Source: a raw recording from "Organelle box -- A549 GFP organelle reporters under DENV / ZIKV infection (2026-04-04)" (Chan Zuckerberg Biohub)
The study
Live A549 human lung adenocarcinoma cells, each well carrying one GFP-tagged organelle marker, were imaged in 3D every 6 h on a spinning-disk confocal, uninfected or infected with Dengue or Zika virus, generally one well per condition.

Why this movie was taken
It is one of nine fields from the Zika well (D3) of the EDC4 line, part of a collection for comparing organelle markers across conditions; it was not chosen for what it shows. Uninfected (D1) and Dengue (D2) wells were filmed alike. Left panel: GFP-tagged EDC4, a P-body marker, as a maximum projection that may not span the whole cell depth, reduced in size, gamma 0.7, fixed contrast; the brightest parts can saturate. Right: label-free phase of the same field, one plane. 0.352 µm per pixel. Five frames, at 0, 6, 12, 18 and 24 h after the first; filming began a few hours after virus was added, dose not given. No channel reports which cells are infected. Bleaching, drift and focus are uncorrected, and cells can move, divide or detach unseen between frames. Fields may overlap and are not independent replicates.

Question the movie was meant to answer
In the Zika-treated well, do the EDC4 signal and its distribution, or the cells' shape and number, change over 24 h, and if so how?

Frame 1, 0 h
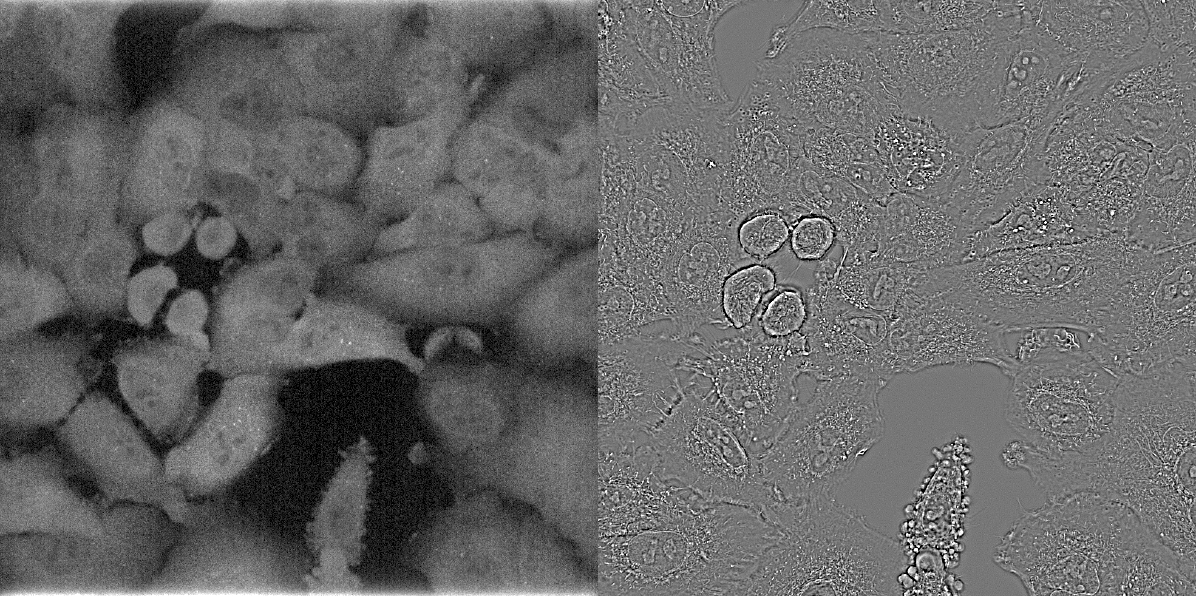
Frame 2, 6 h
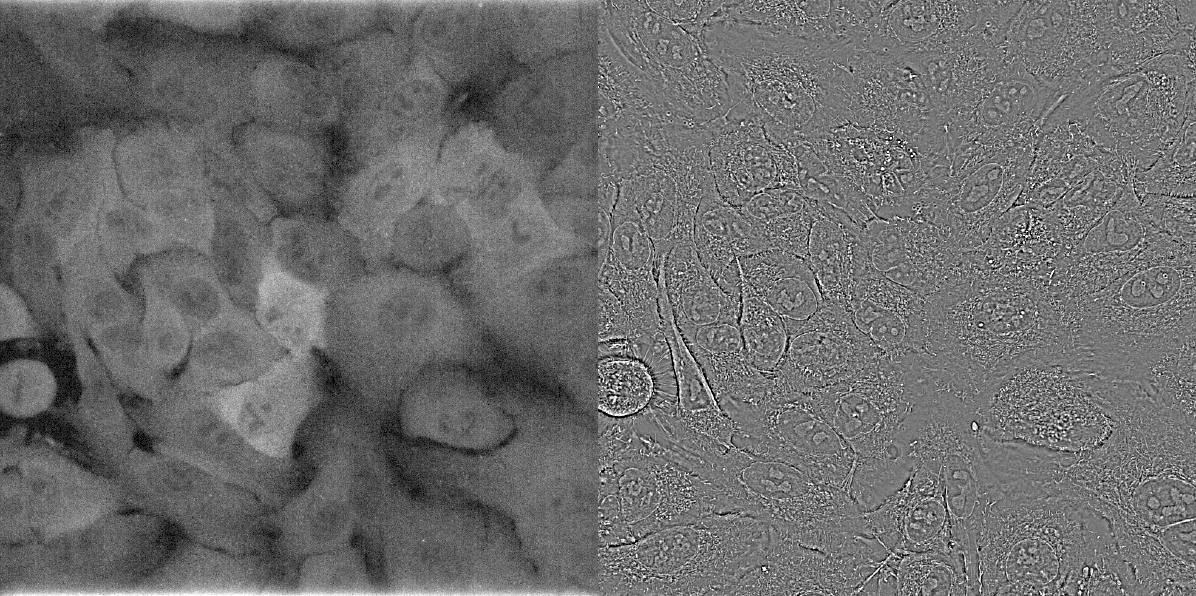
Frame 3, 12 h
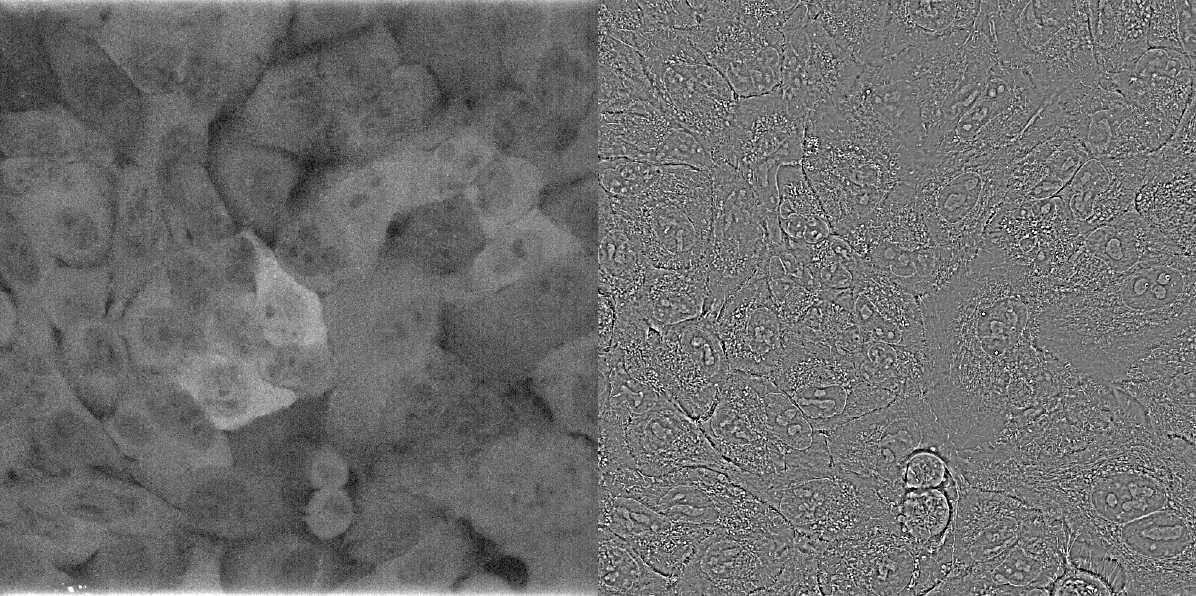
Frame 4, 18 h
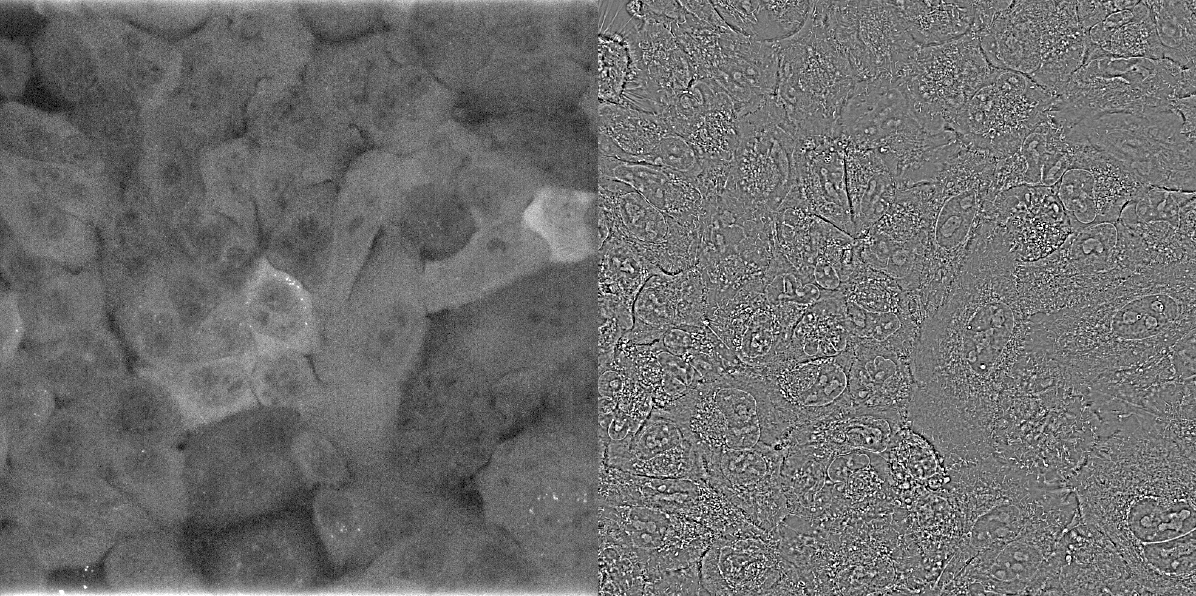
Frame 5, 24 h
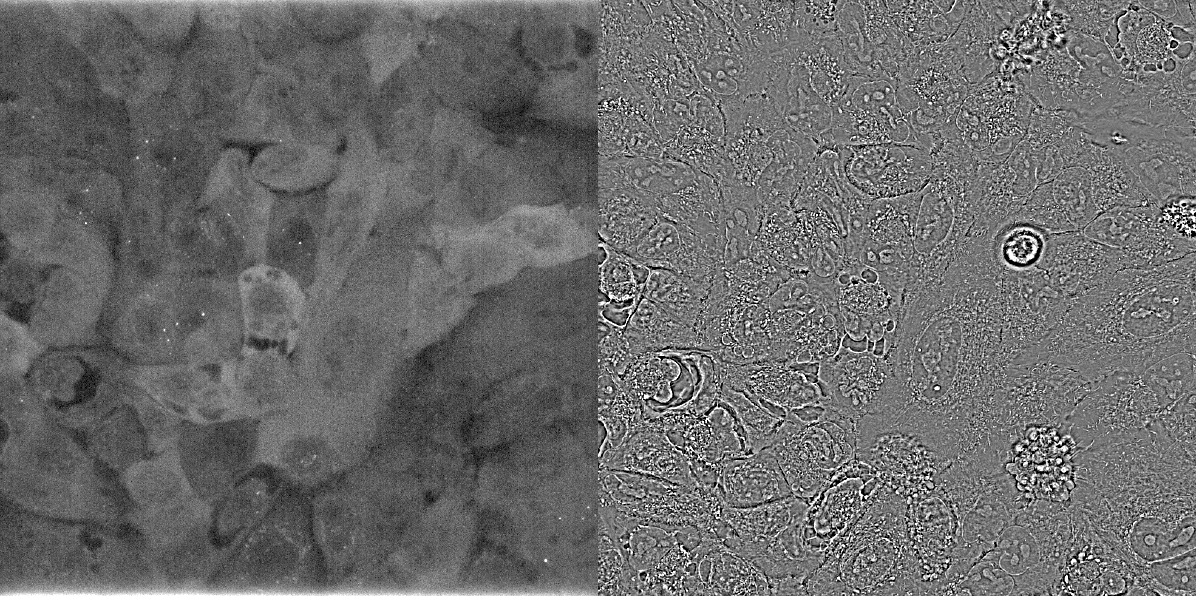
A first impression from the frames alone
Large EDC4-poor vacuoles appear within one 6 h interval while most of the sheet stays attached. At 24 h the frames show smooth, round EDC4-poor compartments around the nucleus of the upper bright cell, holes in its partner, and matching clear vesicles in phase. At 18 h the same cells had none. In other work Zika swells the ER into such vacuoles before a paraptosis-like death, and the notes report the same picture in another Zika field but not in an equally confluent uninfected one. It is an inference that these are swollen ER in infected cells: endosomes or macropinosomes would also exclude cytosolic EDC4, and no channel marks infection.

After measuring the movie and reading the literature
Bubble-like cavities in some Zika-well cells at 24 h
At the last time point two cells in two of three Zika-well fields hold clear cavities inside their own cytoplasm, while other dark holes in the same images could be gaps between cells; nothing here shows that the virus or the endoplasmic reticulum is responsible.

The tests that would tie these cavities to Zika or to the ER (viral antigen, an ER or endosome marker, blind scoring, a second infected well) cannot be run on this material. What can be shown is narrower than the first reader's claim.

By 24 h the upper of two EDC4-bright cells holds round cavities, seen as holes in the EDC4 signal and as clear bright-rimmed vesicles in phase. The same cell had none at 12 or 18 h. Cells differ in EDC4 brightness, so the rim around a hole can tell whose cytoplasm encloses it. For 2 of 3 cavities in this cell the outer rim is 1.7-1.8 times as bright as what lies beyond. In one cell of another Zika field, ZIKV_8, this holds for 3 of 5 (1.7-2.8). Arbitrary dark spots at 24 h have a median near 1.05 and a 90th percentile of at most 1.36, and four rays through obvious clefts gave at most 1.26. So two cells very probably contain true vacuoles. The cut-off was chosen after the fact.

The same test went against the rest. The upper right cell has a striking collar of compartments in phase, but 0 of 5 pass. The dark band between the bright cells gives 0 of 3, and the partner 1 of 3, in angular marginal holes. The crowded cells at left show crescents and clefts around contracting cells. Where neighbours are equally bright the test is weak, so failure leaves the place undecided.

By unblinded eye, 2 near-confluent uninfected fields and 1 dengue field had no such cell, and a third Zika field had only a solitary sphere. All fields of a condition share one well. Three automatic detectors failed to give a trustworthy vacuole count.

A maximum projection can merge layers and can make overlying cytoplasm look like a rim, or hide shallow vacuoles. It is unlikely to create the holes, because single-plane phase shows the same outlines. Gamma was reversed before measuring; saturation is negligible. Six-hour sampling means that 'within 6 h' is an upper bound on their appearance.

The best explanation remains Zika cytopathic vacuolation in a few cells, beside clefts left by contracting neighbours, at about 55% for the virus as cause and 40% for ER origin. Macropinosomes, crowding and a well effect remain open. Zika vacuolation is established in other cells: the nearest paper opened, PMC9555206, found it in 88% of infected neural progenitors, and a review describes ER-derived vacuoles. No paper accompanies these data. At most, this adds two A549 cells of unproven infection to a known picture.

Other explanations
1. Intercellular fluid pockets left by contracting cells, bridged by retraction strands. For: 0 of 5 collar cavities and 0 of 3 band cavities pass the rim test; ring-shaped and crescent clefts exist around contracted cells in the same fields. Against: rims in the upper bright cell and in ZIKV_8. About 15-20% for those two cells; about even for the upper right collar; more likely than not for the band, the left-hand crescents and most angular holes.
2. Macropinosomes or endosomes. For: they would exclude cytosolic EDC4 identically. Against: nothing measured. About 25%.
3. Crowding, medium exhaustion, phototoxicity or a well effect. For: appears at the densest, last frame, in one well; dead cells occur also under dengue. Against: two comparably crowded uninfected fields lack it, unblinded. About 25% as the cause.
4. Floating sphere or lipid droplet: possible for the ZIKV_5 sphere only.
5. Focus, bleaching or display artefact: unlikely, since the cavities register in GFP and in single-plane phase.
Percentages concern separate questions (place, origin, cause) and do not sum to one.

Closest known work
Nearest opened: PMC9555206, vacuoles in 217 of 247 (88%) Zika-infected neural progenitors, with heparin reducing them. Same: clear vacuoles in Zika-exposed cells. Different: infection shown per cell, neural cells, and a majority of cells rather than a few.

PMC6971992 (opened): review describing ER-derived vacuoles by time-lapse and electron microscopy in Zika infection, leading to paraptosis-like death. Same picture; no A549 data in the passages read.

PMC7508361 (opened): paraptosis-like vacuolation in Zika-infected human myoblasts, electron microscopy at 48 h.

Monel et al. 2017 EMBO J, PMC5470047: tried, not in the open collection, known only through the papers above; HeLa, fibroblasts and astrocytes.

PMC7349056 (opened): wild-type A549 with low-dose Zika, confluence unaffected over six days; no vacuoles mentioned in the passages read.

PMC13288479 (opened for these words): Zika in A549; no match for 'vacuol' or 'paraptosis'.

PMC7697661 (abstract only): vacuoles in Zika-infected neural progenitors. PMC4329815 (abstract only): macropinosome vacuolation, the rival origin.

What is left as new: at most, live images of the same kind of change in two A549 cells, infection unproven.

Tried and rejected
Against the reading:
- The rim test failed for all 5 cavities of the upper right cell, all 3 of the band, 2 of 3 of the partner, 1 of 3 of the upper bright cell and 2 of 5 in ZIKV_8. 7-16% of arbitrary dark spots exceed 1.25, so only values well above that count.
- The body reference in a check falls partly on the nucleus in the upper bright cell (min/body 1.05-1.16) and is not used. A hand-placed sample of the left strand of the band read only 267, like the neighbour's 261, although 412-422 was found lower down.
- The shallow dip in the round cavities (198-285 in a cytoplasm of 350-450) shows that they do not span the cell depth or are blurred.

Detectors:
- GFP hole plus phase rim: 24 h counts 19, 9, 21 Zika, 2, 2 uninfected, 6 dengue, but the crops viewed were mostly clefts; not used as vacuole counts.
- Strict phase basins: two objects only, missed ZIKV_8; its zeros mean nothing.
- Ranked top-hat: found the ZIKV vacuoles, but also dead blebbing cells; at its stricter cut dengue had 3 at 24 h, as many as ZIKV_2.

Three phase circles in uninfected_3 had no matching large EDC4 hole; read as nuclear lobes. Not opened (limit of five): ZIKV_1, uninfected_0, DENV_2, DENV_8.

